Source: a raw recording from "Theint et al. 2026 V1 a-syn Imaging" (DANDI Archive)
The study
Lewy body dementias involve alpha-synuclein aggregates in cortical neurons and impaired visual perception. The authors inject primary visual cortex (V1) of Thy1-jRGECO1a mice with alpha-synuclein pre-formed fibrils, which seed aggregates, or a control solution, and image the awake mice through a cranial window over the following months.

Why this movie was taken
It is one of many recordings, of spontaneous activity or of responses to drifting gratings, at different times and depths. Here mouse 122 (male), awake and head-fixed, faces a black screen 7 months after injection; the file does not say which injection it got. Two-photon imaging of upper-layer V1, 92 µm deep. jRGECO1a brightens in neurons and their processes when they fire; it does not report aggregates. Left: fluorescence. Right: the same field as rise above each pixel's 30th percentile in this clip, black 0% to white +60%; faint flickering grain is photon noise. Pixels 1.1 µm, each panel about 410 µm wide. The clip is a 59.6 s excerpt of a longer recording, 150 frames 0.4 s apart, each averaging 4 raw frames, so fast events are blurred. Frames are rigidly aligned; motion in depth and bleaching are not corrected. No stimulus is given.

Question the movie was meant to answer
Without visual stimulation, which neurons or processes in this field change in brightness, when, and how often or how much together?

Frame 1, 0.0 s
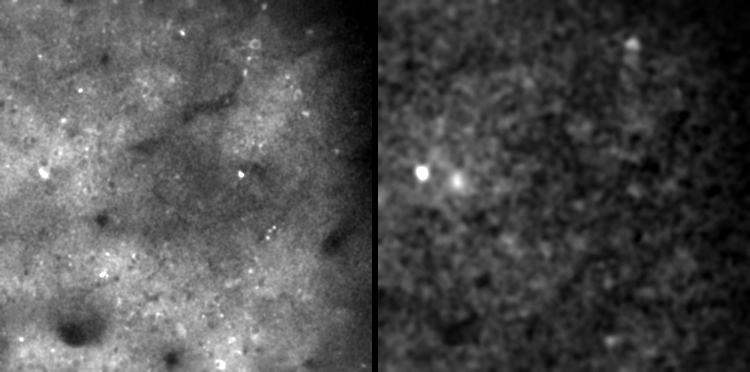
This is the superficial network of primary visual cortex, at a depth where layer 1 gives way to layer 2. Most of the jRGECO1a signal here comes from neuropil, a dense felt of apical dendrites and axons, with only a few cell bodies. The sensor sits in the cytoplasm, so some cell bodies appear as small rings around an unlabelled nucleus. Blood vessels carry no sensor and leave dark gaps and a dark branching streak. When a neuron fires, calcium enters through voltage-gated channels and the sensor brightens, then dims fast: in Thy1-jRGECO1a lines the signal halves in 0.11 to 0.18 s (PMC6181368), under half a frame here. In the dark, firing reflects internal drive, including arousal and movement. The experiment asks whether seeded alpha-synuclein changes such activity, but this mouse's injection is unknown.

The neuropil is already modestly raised, about 10% above its baseline across the field, so the network is not at rest. Two compact structures about 40 µm apart are far above their own baseline, the stronger coinciding with a bright body in the raw image. They are probably somata or thick dendrites, already active when the clip opens. One ring-shaped cell body near the far upper edge is weakly raised. Many other bright puncta show no rise, so their brightness is not current firing; in these mouse lines the sensor accumulates in lysosomes (PMC6181368). They cannot be read as aggregates.

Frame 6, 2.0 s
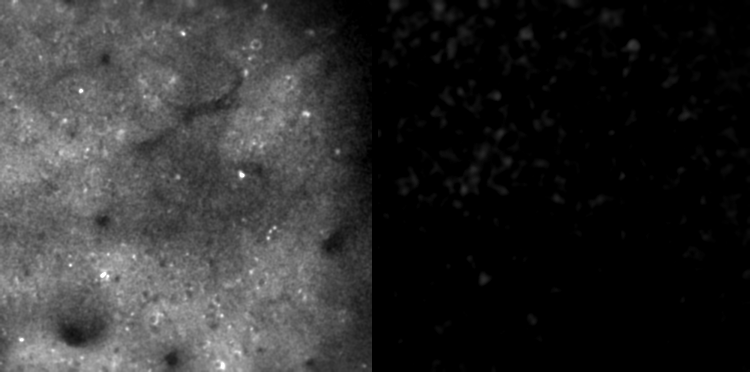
The superficial network goes through a shared burst and then falls silent. At 0.4 s about fifteen compact structures are raised, several within about 100 µm of the opening pair, and neuropil stands about 20% above baseline across the whole field. Near the far upper edge, two neighbouring ring-shaped cell bodies rise together, peak at 0.4 to 0.8 s and fade in place, gone by 2.4 s; that outlasts a single transient, so they probably kept spiking at a falling rate. Single spots elsewhere follow at 1.2 and 1.6 s.

Between 1.6 and 2.0 s the neuropil loses about 14% in one frame. The sensor is fast enough for this when shared input simply stops. The bright inactive puncta hold their brightness to within a few per cent meanwhile, so a change in laser power or light collection does not explain the fall, and a felt this even should look much the same a micrometre or two deeper. A withdrawal of input to dendrites and axons, perhaps with falling arousal or the end of a movement, is the likelier cause. The stronger opening structure fades from 0.4 to 0.8 s, as expected of a cell that stops firing.

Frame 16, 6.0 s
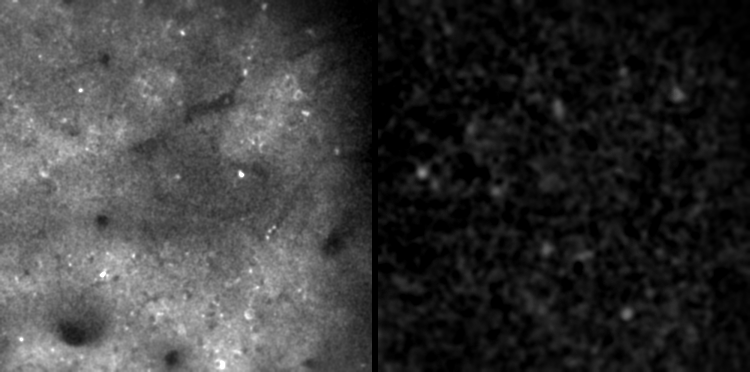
The network passes through a trough and recovers. Neuropil lies about 11% below its baseline at 2.4 and 2.8 s with almost no compact structure raised, then climbs over about 1.2 s to about 6% above it at 4.0 s and hovers there with small dips. Bright inactive puncta again stay constant, so this looks like shared input to dendrites and axons switching off and returning; whether arousal or movement drives it cannot be told, since neither is recorded in the file. The two upper-edge ring cells remain silent.

As the neuropil recovers, two structures about 200 µm apart brighten in the same frame, 3.6 s. One halves by 4.0 s, the other holds to 4.0 s and then drops, so they share an onset but not a duration, as two neurons drawn in by a common input might. The structure that was strongest at the opening rises again in the same place from 5.2 to 6.0 s, which supports reading it as a neuron that fires recurrently. A ring-shaped cell near the shaded edge also starts to appear at 5.6 to 6.0 s.

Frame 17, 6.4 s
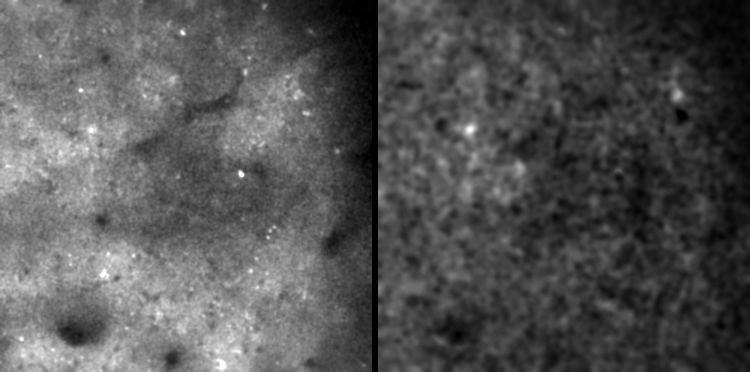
The superficial neuropil jumps by about 14% within one frame across the field, most strongly on the side away from the dim, shaded edge. A shared burst of input to dendrites and axons, perhaps with arousal or movement, explains this best: the bright inactive puncta as a group do not gain with it, so neither illumination nor light collection rose. In mouse V1, neuropil fluctuations unrelated to a stimulus are known to be coherent over at least 200 µm (PMC5519560). The large vessel's core brightens only slightly, as expected for a lumen without sensor that catches some light from active tissue around it.

A small shift of the section does accompany the event. One bright inactive punctum near the shaded edge dims by about a quarter while the ring-shaped cell about 20 µm away, already growing since 5.6 s, stays raised. Beside this, one compact structure in the brighter neuropil rises steeply from a faint trace at 6.0 s and newly appears in the raw image, probably a soma or thick dendrite that fired. Most compact structures that stood out at 6.0 s have faded, which a fast sensor allows even for cells that fired at different times.

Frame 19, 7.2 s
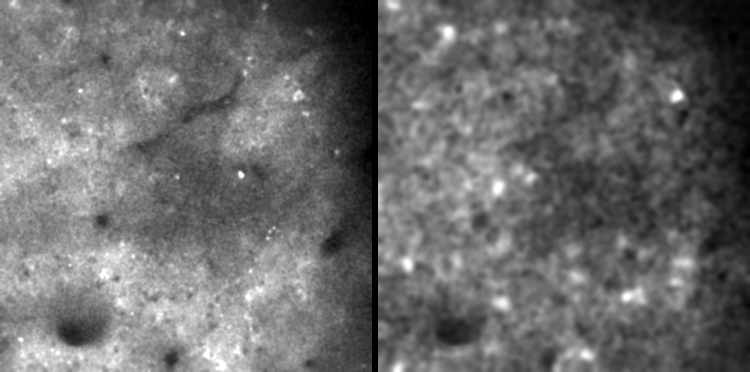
The superficial network shows its widest rise so far. Neuropil was already about 17% above baseline at 6.4 and 6.8 s; by 7.2 s it reaches about 27%, less in the shaded central band, and about twenty compact structures brighten in several separate places. A shared burst of input, perhaps with arousal or movement, could drive calcium into many dendrites and somata within one 0.4 s frame. The inactive puncta gain far less than the neuropil, so most of this field-wide rise is probably calcium.

Which cells stand out is less certain. The fixed texture of the tissue changes in the same frame and several bright structures and small dark gaps newly appear, so the section has probably moved by a small distance and revealed some of these structures as well as their firing. The ring-shaped cell near the shaded edge is now strong, while the inactive punctum beside it stays dim. The structure followed from 6.4 s peaks at 6.8 s and has lost most of its rise by 7.2 s; the sensor halves within 0.2 s in this line, so that is ordinary clearance after firing.

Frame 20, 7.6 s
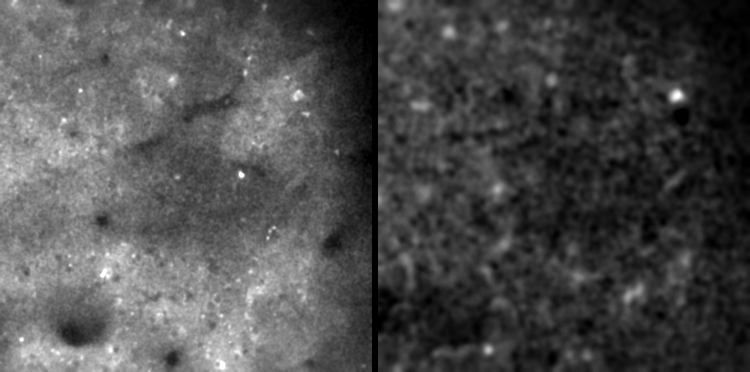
The superficial network gives up about half of its wide rise within one frame. Neuropil drops from about 27% to 13% above baseline everywhere at once, still well raised. With a sensor that halves in under 0.2 s, a shared input that weakens would look just like this; the vessel, dark gaps and bright puncta keep their places, and the puncta keep their brightness, so calcium clearance is the simplest account of the drop.

The compact structures split. Several lose part of their rise but stay above baseline in place, as expected if somata or dendrites fired and calcium is being pumped out. Others vanish, while faint curved and elongated profiles, probably processes, appear nearby; here a slightly different section may contribute. The strongest remaining structure is the ring-shaped cell near the shaded edge, which holds its brightness while neuropil falls. The dark spot about 20 µm from it is a bright inactive punctum that has dimmed, so a small shift in depth has probably helped bring this cell into view, on top of any firing.

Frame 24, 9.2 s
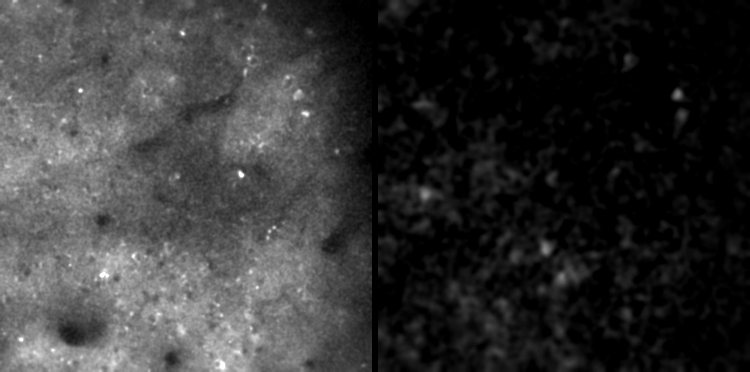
The superficial network settles back toward a quiet state as shared input fades. Neuropil declines unevenly over 1.6 s, most clearly between 8.0 and 8.4 s, and much of it lies at or below baseline by 9.2 s, while the vessels largely hold their places. This pace is slower than the sensor's own decay, so input probably wanes rather than stops.

A compact structure near the far upper edge fades in place after 8.0 s, over longer than one transient lasts, so a soma or dendrite probably goes on firing at a falling rate. The ring-shaped cell beside the shaded edge also dims over about a second, while the inactive punctum 20 µm away regains its full brightness. That reciprocal change shows the section moving back, so the cell's loss cannot be put down to calcium alone.

Elsewhere timing is scattered: one structure is raised from 7.2 to 8.0 s and gone by 8.4 s, and another, amid the lower neuropil, appears at 8.4 s, peaks at 8.8 s and persists at 9.2 s. That last rise is probably sparse, local firing. A further structure on the side away from the shade fluctuates without vanishing, perhaps through repeated activity.

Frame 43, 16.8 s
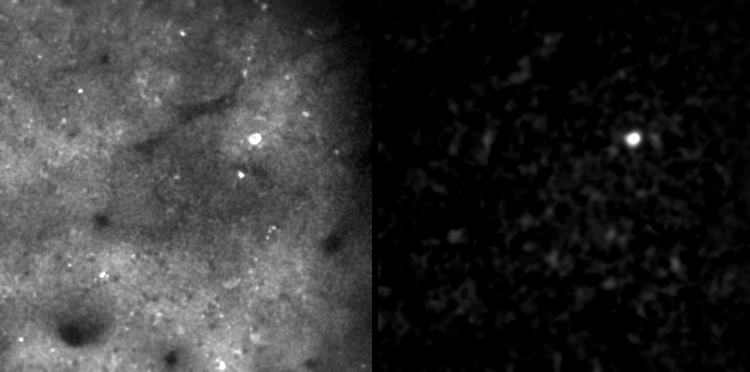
The superficial network is now in a sparse regime, with single cells becoming active one after another while the surrounding neuropil stays near baseline. The structure that rose at 8.4 to 8.8 s peaks at 9.6 s and stays raised to 12.4 s, then rises again at 13.2 s, far longer than one transient, so it probably fired repeatedly. About 20 µm away, a small ring-shaped cell body flashes strongly at 10.8 s, fades within two frames, and fires again from 12.8 to 14.4 s. In the same 10.8 s frame a soma beside the vessel, about 150 µm from it, also brightens and stays strong at 11.2 s, so two distant neurons briefly overlap without a neuropil event.

The recurrent neuron near the edge opposite the shade fires at 12.4 s and again with a peak at 15.6 s; it is gone by 16.8 s. Then the soma beside the vessel, about 15 µm across, reaches the top of the scale, probably with a strong burst, its second main one. Neighbouring neuropil does not follow, so this is not a population event, and the main vessels hold their places.

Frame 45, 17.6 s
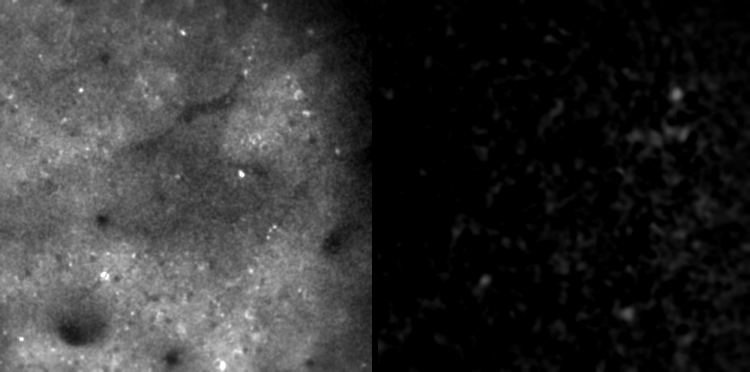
The strongly active neuron beside the vessel is now losing its signal in place, which supports a real burst of firing at 16.8 s. At 17.2 s it is still clearly raised at the same position, and the raw image shows a small ring, as expected for sensor in the cytoplasm around an unlabelled nucleus. By 17.6 s its rise is almost gone and only small puncta remain there. From 17.2 to 17.6 s it falls about fivefold, equivalent to halving in somewhat under 0.2 s, which matches the clearance known for jRGECO1a in Thy1 lines (0.11 to 0.18 s; PMC6181368), so no movement is needed to explain it.

Activity stays sparse around it. A weak structure about 45 µm away is raised only at 17.2 s. At 17.6 s the ring-shaped cell near the shaded edge reappears in the raw image with a weak rise, while neuropil remains at or slightly below baseline. These do not share the neuron's time course, so no shared event is visible.

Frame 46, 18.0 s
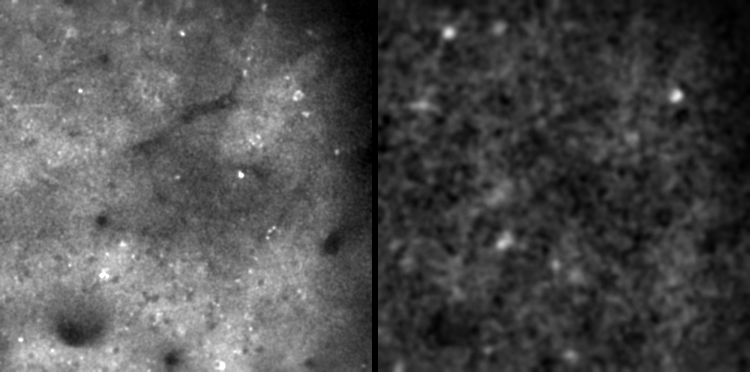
The superficial network lifts sharply: neuropil gains about 16% within one frame across the field, to 13% above baseline, the largest single-frame gain so far. The bright inactive puncta do not gain with it, so light collection did not change and a brief shared input to dendrites and axons is the likeliest cause, perhaps with arousal or movement. A few compact structures rise much more.

Most of these are the same structures that were raised at 7.2 to 7.6 s, including one near the far upper edge, one in the lower half and the ring-shaped cell near the shaded edge, faint at 17.6 s and now strong. Two accounts fit. The same group of cells could be driven by each shared input, or the same slightly shifted section could return and reveal them; the fixed tissue texture does move the way it did at 7.2 s, so the second is at least part of it. A thin, straight process, probably a dendrite or axon lying in the plane, newly appears with a matching elongated rise; it either filled with calcium or entered focus.

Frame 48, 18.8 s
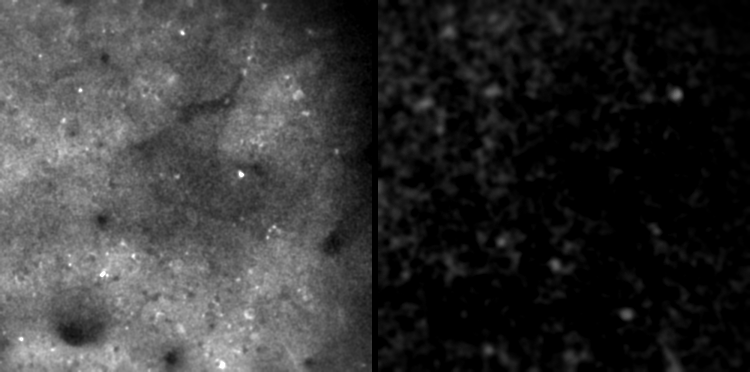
The network clears calcium after its brief shared rise. Neuropil falls from 13% above baseline at 18.0 s to about 9% at 18.4 s and is near baseline at 18.8 s, apart from part of the tissue away from the shade. This is slower than the sensor's own decay, so input probably waned over about half a second. The inactive puncta lose a few per cent at most.

The ring-shaped cell body near the shaded edge dims in place from 18.0 through 18.8 s, as does a structure in the lower half of the field. Both suggest a brief burst, although the ring's outline has softened by 18.8 s and the fixed tissue texture is moving back, so part of their loss may be section. About 60 µm from that second structure, another compact one is faint at 18.0 s, peaks at 18.4 s and dims in place, a staggered time course that favours local firing. The straight process has lost its rise by 18.4 s, which a fast sensor allows; whether it fired or crossed the focal plane cannot be told.

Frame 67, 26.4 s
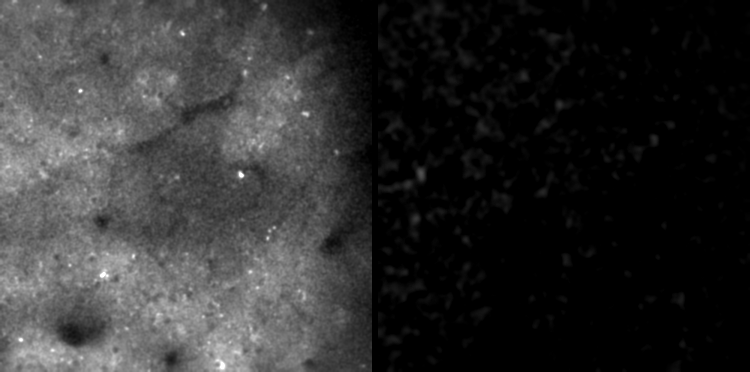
The superficial network stays sparse, with a few neurons or dendrites active at different times. The clearest is the compact cell near the edge opposite the shade, active since the clip opened. It does not fire once and decay but bursts at least three times: at 22.4 to 22.8 s, at 24.4 s, and most strongly at 25.6 s, with near silence between and a weak tail to 26.8 s. The 24.4 s burst falls in a neuropil low, while the 25.6 s burst coincides with a brief neuropil lift of about 8% that is gone by 26.0 s. So the cell is not simply a readout of the shared signal, which argues against a field-wide artefact. A faint thin process beside it at 26.4 s could be its dendrite, but the link is a guess.

Another structure, in the lower half, is strong at 19.6 and 20.0 s, and the small ring-shaped cell that fired at 10.8 s flashes again at 20.8 s, almost gone one frame later. A ring-shaped cell body beside the large vessel is raised around 24.0 s, with a spot at nearly the same place at 20.0 s, perhaps repeated firing. Neuropil otherwise stays within a few per cent of baseline.

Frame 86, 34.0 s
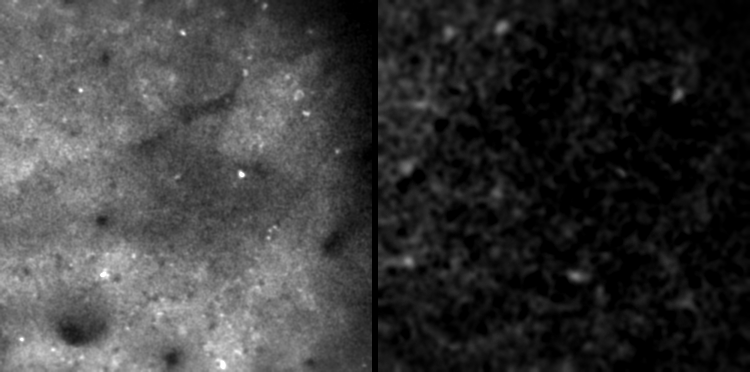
The superficial network leaves its quiet state and the imaged section begins a lasting shift. Neuropil stays low through 28.8 s, lifts about 8% at 29.6 s and eases over the next second or so, then lifts again at 32.4 and 32.8 s, dips at 33.6 s and is back above baseline at 34.0 s. Fluctuating shared input, perhaps arousal, fits these short lifts.

Firing before the shift is sparse. The recurrent cell opposite the shade bursts once more at 28.4 s. In the lower field two structures about 50 µm apart are active together from 31.2 to 32.4 s while neuropil is flat, a small local coactivation.

At 32.4 s the ring-shaped cell near the shaded edge becomes strong and stays raised to 34.0 s, together with the upper-edge structure, another opposite the shade, and the thin straight process, all fading afterwards. The upper-edge structure and the process are the ones that came up together at 18.0 s, and the fixed tissue texture is changing too, so the same neighbouring section has probably moved into view. That makes the group's joint onset weak evidence of shared firing, and it can also explain why the recurrent cell opposite the shade is dark at 34.0 s.

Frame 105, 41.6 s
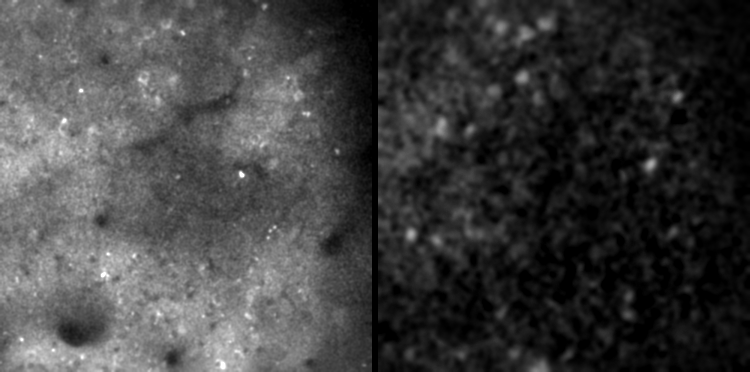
The network now alternates between shared lifts and brief silences, and a few neurons fire repeatedly through them. Neuropil stands 7 to 11% above baseline from 35.2 to 36.8 s, collapses to 8% below it in one frame at 37.2 s, recovers to 11% above by 38.4 s, falls again to 9% below at 39.6 s and returns to 10% above at 40.8 s. The inactive puncta change far less, so shared input switching off and on, perhaps with arousal or movement, is likelier than a change of light or focus.

The ring-shaped cell near the shaded edge is strong from 35.2 to 38.4 s, weaker but still present at the 37.2 s collapse, weak at 38.8 to 39.6 s, and strong again at 40.0 to 41.2 s. The section had shifted before this, so its presence owes something to focus, but these ups and downs favour recurrent firing. Two cells about 40 µm apart near the opposite edge peak together at 37.6 to 38.0 s; one has been raised since 34.8 s, the other nearly vanished at 37.2 s, so they overlap without sharing a time course. In the upper field one ring-shaped cell is brightest at 40.4 s, and a different ring about 110 µm away flashes one frame later, at 40.8 s, and decays over the next three frames.

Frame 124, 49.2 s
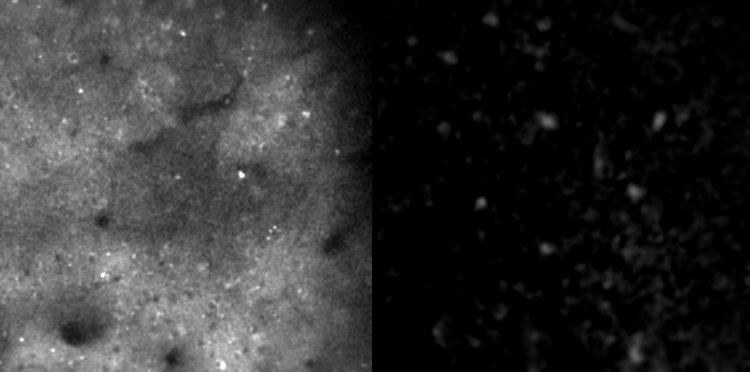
The clearest activity is still the ring-shaped cell near the shaded edge, which fires in several bouts rather than one long decline. It is strong at 43.6 to 44.0 s, when its ring stands out in the raw image, falls to under half by 44.8 s, climbs again to a second peak at 46.4 s, fades, and rises briefly once more at 48.0 s. With a sensor this fast, each re-rise needs new spikes. The bouts follow neuropil only loosely: the first outlasts a neuropil rise at 43.2 s, and the second peaks just after one at 46.0 s.

A second structure about 80 µm away is raised for most of the interval but missing at 45.6 and 46.0 s, so the two are only loosely coupled. Near the far upper edge, two ring-shaped cells about 20 µm apart alternate and then coincide: one fires at 44.4 to 45.2 s, the other at 46.0 s, and both at 47.2 s. From 48.4 s neuropil falls below baseline and the fixed tissue texture drifts; the shaded-edge ring disappears in these same frames, while by 49.2 s another structure appears about 30 µm away, so a section change probably contributes to that last loss.

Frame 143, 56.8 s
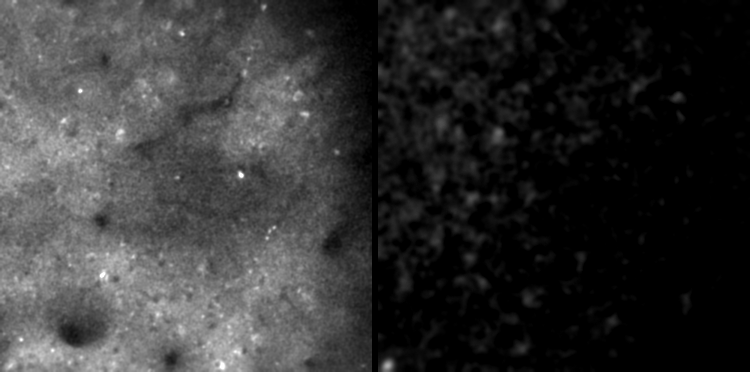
The superficial network recovers from one of its deepest lows through two short shared lifts. Neuropil lies 10% below baseline at 50.0 s, climbs to about 5% above by 51.2 s, slips back below baseline from 51.6 to 52.4 s, and lifts again at 52.8 s, after which it stays within a few per cent above baseline through 56.4 s. Inactive puncta do not follow the first rise, so renewed input to dendrites and axons, perhaps from arousal, is the likely cause. By 56.8 s what remains of the rise lies mainly opposite the shaded edge; regional input or a tilt of the tissue could explain that.

The ring-shaped cell near the shaded edge returns weakly at 50.4 s and peaks at 50.8 s as neuropil recovers, then stays strong through the neuropil dip and declines over more than two seconds, gone by 53.6 s. That is many times the sensor's decay, so it probably kept spiking. A compact cell about 235 µm away fires at 51.6 s and is gone by 52.8 s; the two overlap for about a second without lasting coupling. At 54.4 s a ring-shaped cell in the upper field, the one seen at 40.4 s, brightens and is lost by 55.2 s, probably firing again.

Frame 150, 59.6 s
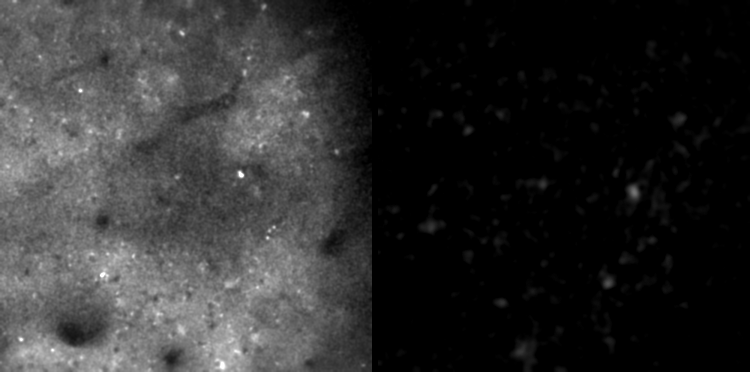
The superficial network goes through a final shared rise and then quiets as calcium clears. Neuropil rises across most of the field at 57.2 and 57.6 s, about 8% above baseline, then declines in steps to below baseline by 59.2 s, while the vessels largely hold their places. This is slower than the sensor's decay, so waning shared input, perhaps falling arousal, fits that pace.

The ring-shaped cell near the shaded edge is strong from 57.2 to 58.4 s, then fades in place by 59.2 s, as expected after sustained firing. It overlaps the neuropil rise, as some of its earlier bouts did and others did not, so coupling is at most loose. By 59.6 s a neighbour about 25 µm away is weakly raised instead, so refocusing may still contribute to its loss. In the lower field, one compact structure is raised from 57.2 to 58.0 s; another about 25 µm away joins at 57.6 s and outlasts it. Two structures opposite the shade are raised around 57.2 to 57.6 s, brief enough for single short bursts with this sensor.

Overall, this clip supports sparse, recurrent firing within a neuropil that rises and falls together, with loose coupling between the two, and says nothing about alpha-synuclein.

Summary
Neurons in superficial V1 signal with brief spike bursts. Each burst lets calcium into somata, dendrites and axons, brightening jRGECO1a until calcium is cleared; in Thy1-jRGECO1a lines the signal halves in under 0.2 s (PMC6181368), so one-frame falls are ordinary. Without stimulation, the activity reflects internal drive.

Here, sparse firing in single cells sat within a neuropil that rose and fell together across the field. Its largest rises were at 0.4 s (about 20% above baseline), 7.2 s (27%) and 18.0 s (13%), with repeated lifts of about 8 to 11% between 25 and 47 s and smaller ones near 51, 53 and 57 s. It fell about 10% below baseline at 2.4 to 2.8, 37.2, 39.6 and 50.0 s. Bright inactive puncta barely changed through most of these events, so shared calcium in dendrites and axons is the likely main cause, not light or focus. From 9 to 29 s neuropil was mostly near baseline apart from 18.0 s and a brief lift at 25.6 s, while single cells fired in turn. The section did move slightly, briefly at 7 and 18 s and lastingly from 32.4 s, and this changed which compact structures could be seen.

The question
The movie answers this in good part. The most recurrent neuron of the first half lies opposite the shade: it rose at 0.0, 5.2 to 6.0, 12.4, 15.6, 22.4, 24.4, 25.6 and 28.4 s, often with flat or low neuropil. A soma beside the vessel fired at 10.8 to 11.2 and 16.8 to 17.2 s. The ring-shaped cell near the shaded edge was raised at 6 to 9 and 17.6 to 18.8 s and in about three quarters of frames after 32.4 s, with peaks near 36, 40, 44, 46.4, 50.8 and 57.6 s; its appearances at 7, 18 and 32.4 s are partly section shifts, its later peaks probably firing. Rises often reached the upper part of the 60% scale. Neuropil patches moved together (typical correlation about 0.8), whereas this ring followed neuropil only weakly (0.2 to 0.4). Cells overlapped briefly, as at 3.6, 10.8, 31.2 to 32.4, 37.6 and 51.6 s. More compact structures were raised when neuropil was high, but uncorrected depth motion leaves exact cell synchrony uncertain.

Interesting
1. Nearly the same group of compact structures came up at 7.2 and at 18.0 s. They could be an ensemble drawn in by each shared input, but the tissue texture shifted the same way both times, and part of the group returned with the lasting shift at 32.4 s. I favour a returning section, with moderate confidence. Fast volumetric imaging with a calcium-independent reference fluorophore would test this.

2. Neuropil rises and collapses within single frames while most cell bodies keep their own schedule. Arousal-linked input from distant axons, or calcium in the tufts of deeper cells, could do this; these mouse lines typically express more in layer 5 than in layer 2/3 (PMC6181368). I am fairly sure most of the change is calcium, unsure of its source. Recording pupil size and running, and imaging axons and local dendrites with separate sensors, would test it.

3. Some bright puncta, including one near the vessel, persist from 0.0 to 59.6 s with no clear rise of their own. They may be sensor trapped in lysosomes, as reported in these lines, or autofluorescent lipofuscin. I am fairly sure they are not firing transiently, but unsure what they are. Spectral imaging, lysosomal and phospho-synuclein staining, and comparison with control-injected mice would help.

